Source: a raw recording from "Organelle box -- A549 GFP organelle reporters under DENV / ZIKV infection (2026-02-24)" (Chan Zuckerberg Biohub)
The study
Live A549 human lung adenocarcinoma cells, each well carrying one GFP-tagged organelle marker, were imaged in 3D every 6 h on a spinning-disk confocal, in two uninfected replicate wells, a dengue-infected well and a Zika-infected well. With this marker there are 8 dengue fields (C1), 9 Zika fields (D1) and 18 uninfected fields (A1, B1).

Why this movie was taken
It is one dengue field (well C1) from a collection made to compare organelles with and without infection; it was not chosen for what it shows. Left: GFP-tagged MAP4, a microtubule marker, as a maximum projection that may not span the cells' whole depth, at gamma 0.7 and fixed contrast; the brightest parts can saturate. Right: label-free phase of the same field, one plane. Scale 0.352 µm per pixel. Only 4 frames, at 0, 6, 12 and 18 h after the first; filming began a few hours after virus was added, dose not given. No channel reports which cells are infected. Cells can move, divide or detach unseen between frames. Bleaching, drift and focus are uncorrected. Fields of one well may overlap and are not independent replicates.

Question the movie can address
Do the MAP4 pattern, cell shape and cell number change over 18 h in a dengue-exposed well, and does any change differ from that in uninfected wells?

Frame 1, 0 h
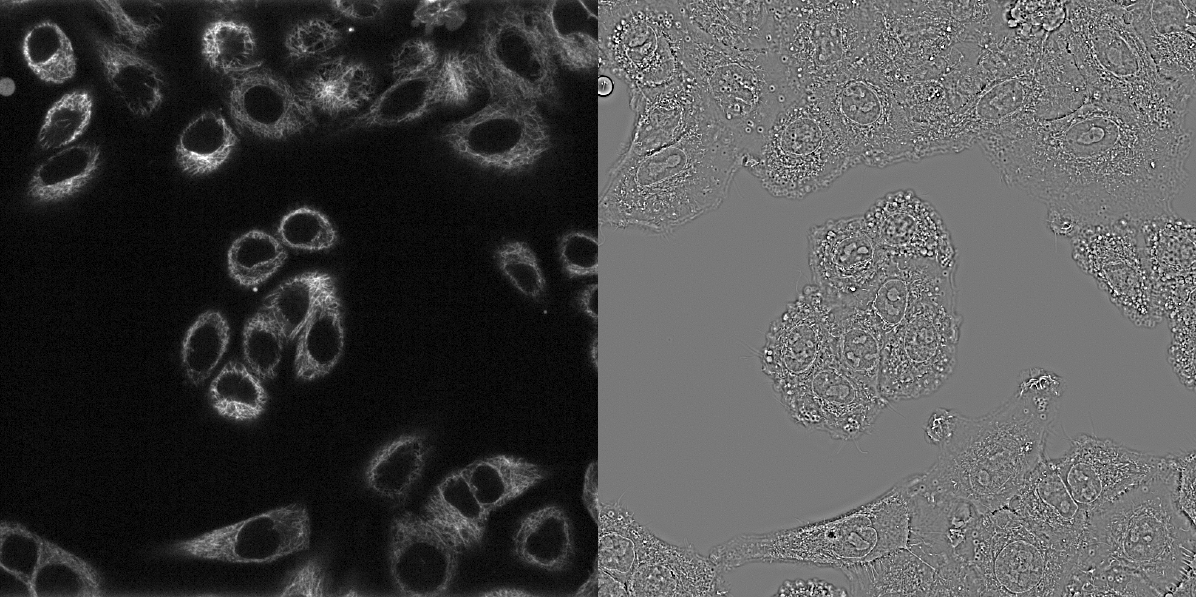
These A549 cells are lung epithelial cells growing as cohesive sheets and islands, and GFP-MAP4 shows their interphase microtubules. MAP4 binds along the microtubule lattice and helps stabilise it; the microtubules in turn position the nucleus and ER, carry vesicles and rebuild into a spindle at division. Dengue virus copies its RNA on remodelled ER membranes. Other work reports that dengue reorganises microtubules, yet drugs that disturb them can raise virus production (PMC4546964), so the experiment asks whether infection alters this network, cell shape or cell number over 18 h.

At this point the cells look mostly healthy and in interphase. Filaments wrap dark nuclei that exclude MAP4, and in one cell of the upper sheet they radiate from a bright focus, probably a centrosome. A central island of about seven cells holds together in the open space, while a cell at the lower sheet's edge is drawn out, with its microtubules aligned along its length. Some cells, including one at the island's top and several at the edge of a neighbouring sheet, are already packed with phase-bright vesicles, so these belong to the starting state. Phase shows flat margins extending well beyond the MAP4 signal, so the projection probably misses thin peripheral cytoplasm. No clear spindle is visible. A blebbed, clustered body at the top edge with diffuse MAP4 is probably a dying cell, but a few dying cells also occur in uninfected cultures. Nothing here identifies infected cells.

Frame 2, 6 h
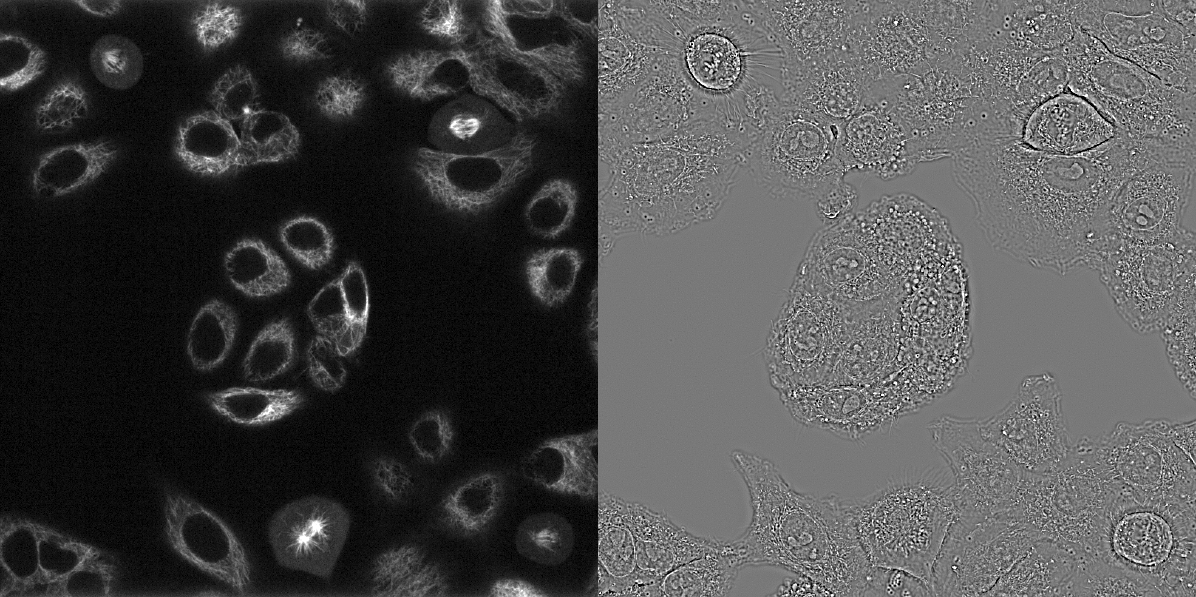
The cells are dividing: at least one division has probably just finished, and several other cells have converted their interphase arrays into spindles. In the upper sheet, where one large cell lay at 0 h, two smaller cells now meet at a bright MAP4 dot, probably the midbody left by cytokinesis; their nuclei lack the large nucleoli of their neighbours, as in early G1. Four cells have bright MAP4 spindles in a diffusely labelled cytoplasm. One, at the lower sheet's edge, has two close asters and is still fairly flat in phase, so it is probably in prometaphase. The upper-sheet cell, with two half-spindles flanking a dark band, is probably in metaphase. The two roundest cells also hold spindles and are anchored by retraction fibres. The haze fits other work in which mitotic phosphorylation of MAP4 weakens its microtubule binding (reviewed in PMC7479186).

Bipolar spindles mean these cells can still enter mitosis, but one frame cannot separate normal cycling from delay, nor show whether they are infected.

The island has become more compact and smooth-edged, and microtubules are bundled around squeezed nuclei along one side, probably from crowding and edge tension. A narrow ruffled process from the upper sheet now reaches the island. The drawn-out cell has apparently shortened and reoriented toward the gap, although it could instead be the prometaphase cell, which lies equally close to its old position. The blebbed body is gone, detached or moved out of view.

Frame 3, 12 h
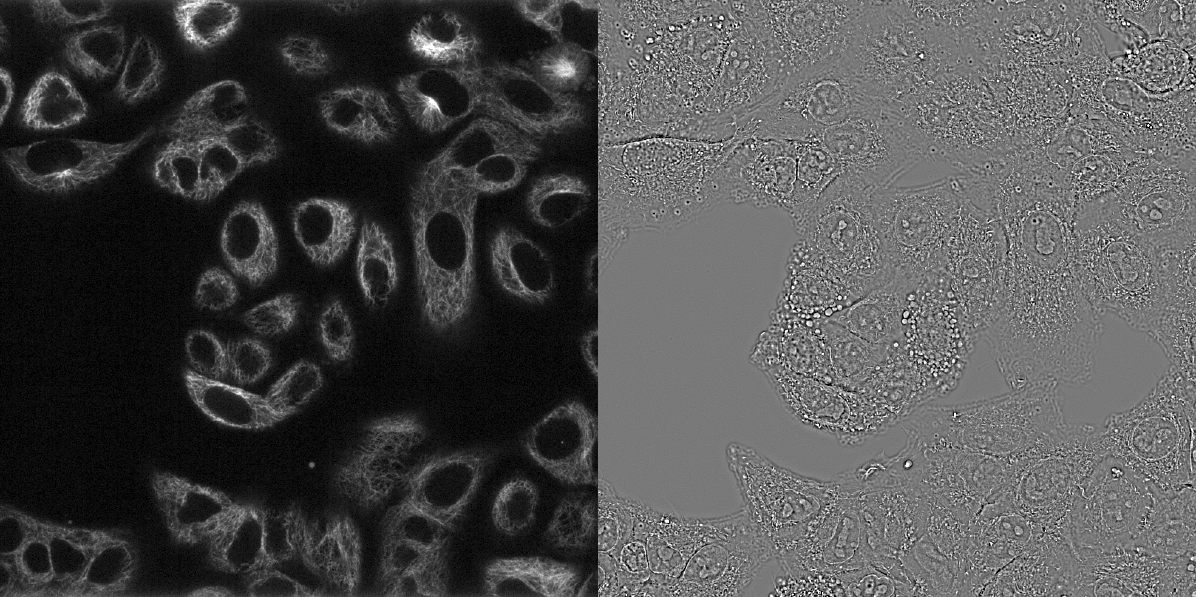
The mitotic cells have probably divided and rebuilt interphase arrays: all four spindles seen at 6 h are gone, and paired or smaller cells with filamentous MAP4 now lie near several of those sites. The pair in the upper-left sheet, lying side by side, is the clearest candidate. The divisions themselves fell between frames, so parentage is inferred, but a lasting mitotic arrest looks unlikely. A newly rounded cell in the upper-right sheet, with a single aster-like MAP4 focus in haze, is probably entering mitosis; small blebs on one flank leave early damage possible. Nearby, a cell's microtubules fan from a focus beside its indented nucleus, probably its centrosome.

The open space is closing, from about a quarter of the field at 6 h to about 15%. The narrow contact between upper sheet and island has broadened until they form one sheet, and a long cell with aligned microtubules sends a flat margin toward the lower sheet. The island holds about ten MAP4 profiles, up from about eight, through division or cells joining.

Phase-bright vesicles have enlarged along the island's flanks, perhaps vacuoles or lipid droplets. Uninfected fields in this set also contain edge cells packed with similar vesicles, so these need not reflect infection; MAP4 there remains filamentous.

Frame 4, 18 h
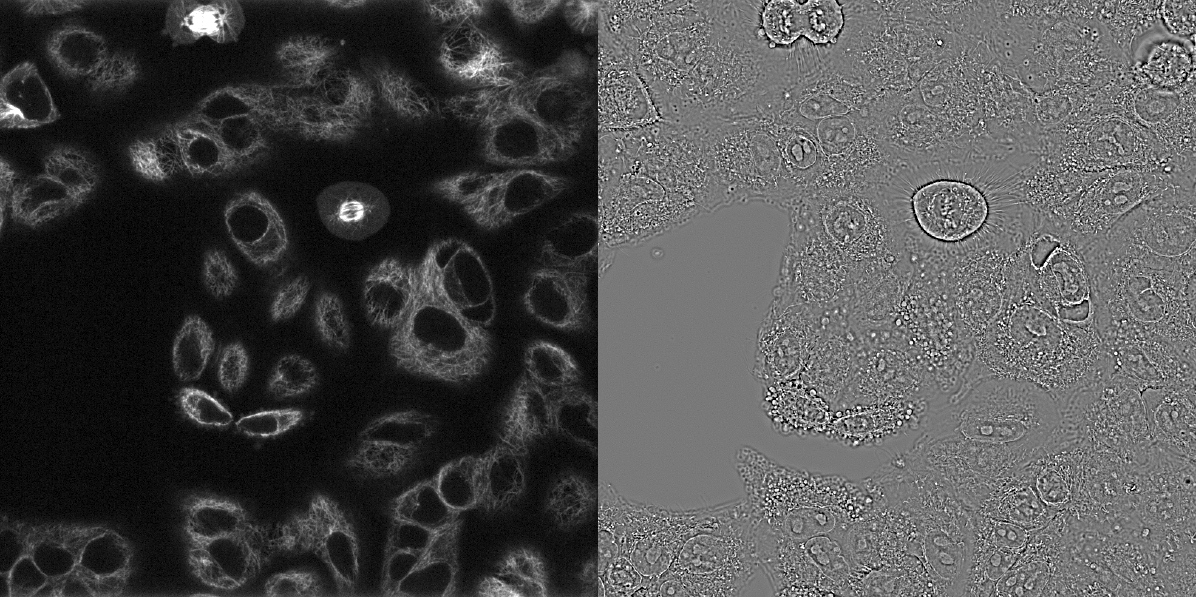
Cells are still dividing, and one is now caught in cytokinesis: the bright interphase cell at the top edge has apparently become two rounded lobes joined at a furrow, with intense MAP4 between them, probably the central spindle. This strengthens the case that mitosis finishes here. A second rounded cell beside the island holds a compact bipolar spindle with short asters, probably near metaphase, and retraction fibres keep it anchored.

One mitosis may have failed. Where the upper-right cell had rounded up at 12 h, a smaller, granular body now sits in a cleared pocket; its aster is gone and only faint, structureless MAP4 remains, as expected of a dying or detaching cell. Another rounded cell with radiating MAP4, cut by the nearby corner, could instead be the same cell displaced, so its fate is not certain.

The gap between the island and the neighbouring sheet has filled with flat, spread cells, while the larger space remains open. The vesicles are less dense along that flank of the island but crowd its lower rim, where MAP4-bright cells lie along the edge.

One oval body is flanked by clear crescents. It has its own nucleus and a thin MAP4 shell, separated at both ends from an outer MAP4 rim continuous with the adjoining cell, so a cell engulfed by its neighbour is more likely than a nucleus between vacuoles, though unproven. Most interphase arrays stay filamentous; any dengue effect needs comparison with uninfected wells.

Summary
A549 cells use one microtubule network for two jobs: in interphase it surrounds the nucleus and organises the cytoplasm, and at mitosis it is rebuilt as a spindle. GFP-MAP4 follows both states. At 0 h nearly all cells had filamentous interphase arrays. By 6 h one pair was probably still joined by a midbody, and four cells held spindles in a diffusely labelled cytoplasm, consistent with known mitotic weakening of MAP4 binding. By 12 h those spindles were gone and paired or smaller interphase cells lay near several of the sites, so the cells had probably divided. At 18 h one cell was apparently in cytokinesis and another held a bipolar spindle, while a cell that had rounded up by 12 h had probably lost its aster and become a small granular body.

Meanwhile the sheets spread, and open space fell from about 31% of the field to 24, 15 and 12% at successive frames. The island became compact and smooth-edged and touched the upper sheet at 6 h, merged with it by 12 h, and was bordered by flat cells across its former gap by 18 h. MAP4 was strong in cells along the island's free edge, probably because crowding and edge tension compress and align their arrays.

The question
The movie answers the first half partly. MAP4 changed mainly with the cell cycle and with cell shape; most interphase arrays stayed filamentous, with no field-wide collapse or bundling. Cells spread throughout and became crowded or elongated in places. Cell profiles appear to increase from 0 to 18 h, but division, entry from outside the field and changes in projected depth cannot be separated. No widespread death is visible, though one rounded cell probably died.

On the second half, three uninfected fields (from both control wells) show no obvious difference: they too keep filamentous arrays, contain spindles and midbodies, and close their open space, from about 30–40% to 5–11%. This field ended slightly more open, at 12%, too small a difference to interpret. Infected cells are unmarked and these are a few fields per condition, so a dengue effect is neither established nor excluded.

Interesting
1. Phase-bright vesicles filled some cells already at 0 h, spread along the island's flank at 6 h, looked larger by 12 h, and crowded its lower rim and a nearby sheet-edge cell at 18 h. They could be lipid droplets, endolysosomes or vacuoles. Uninfected fields also hold edge cells packed with similar vesicles, so stress, crowding or edge position may suffice. Neutral-lipid and lysosome dyes with dengue NS3 staining, in both well types, would test this.

2. An oval body with its own nucleus and MAP4 shell, flanked by clear crescents at 18 h, may be a cell inside a neighbour. In entosis the inner cell lies in a wide vacuole (PMC7563411), which fits, but a nucleus squeezed between vacuoles is not excluded. The existing 3D stack, membrane and nuclear labels, and minute-scale imaging could decide.

3. Four spindles at 6 h, against none clearly seen at 0 h, could reflect partial synchrony after seeding or medium change, slowed mitosis, or chance. Single frames of the uninfected fields hold from none to about three, so four is only slightly high. Mitotic index across all wells would test synchrony, and imaging every few minutes would measure mitotic duration.

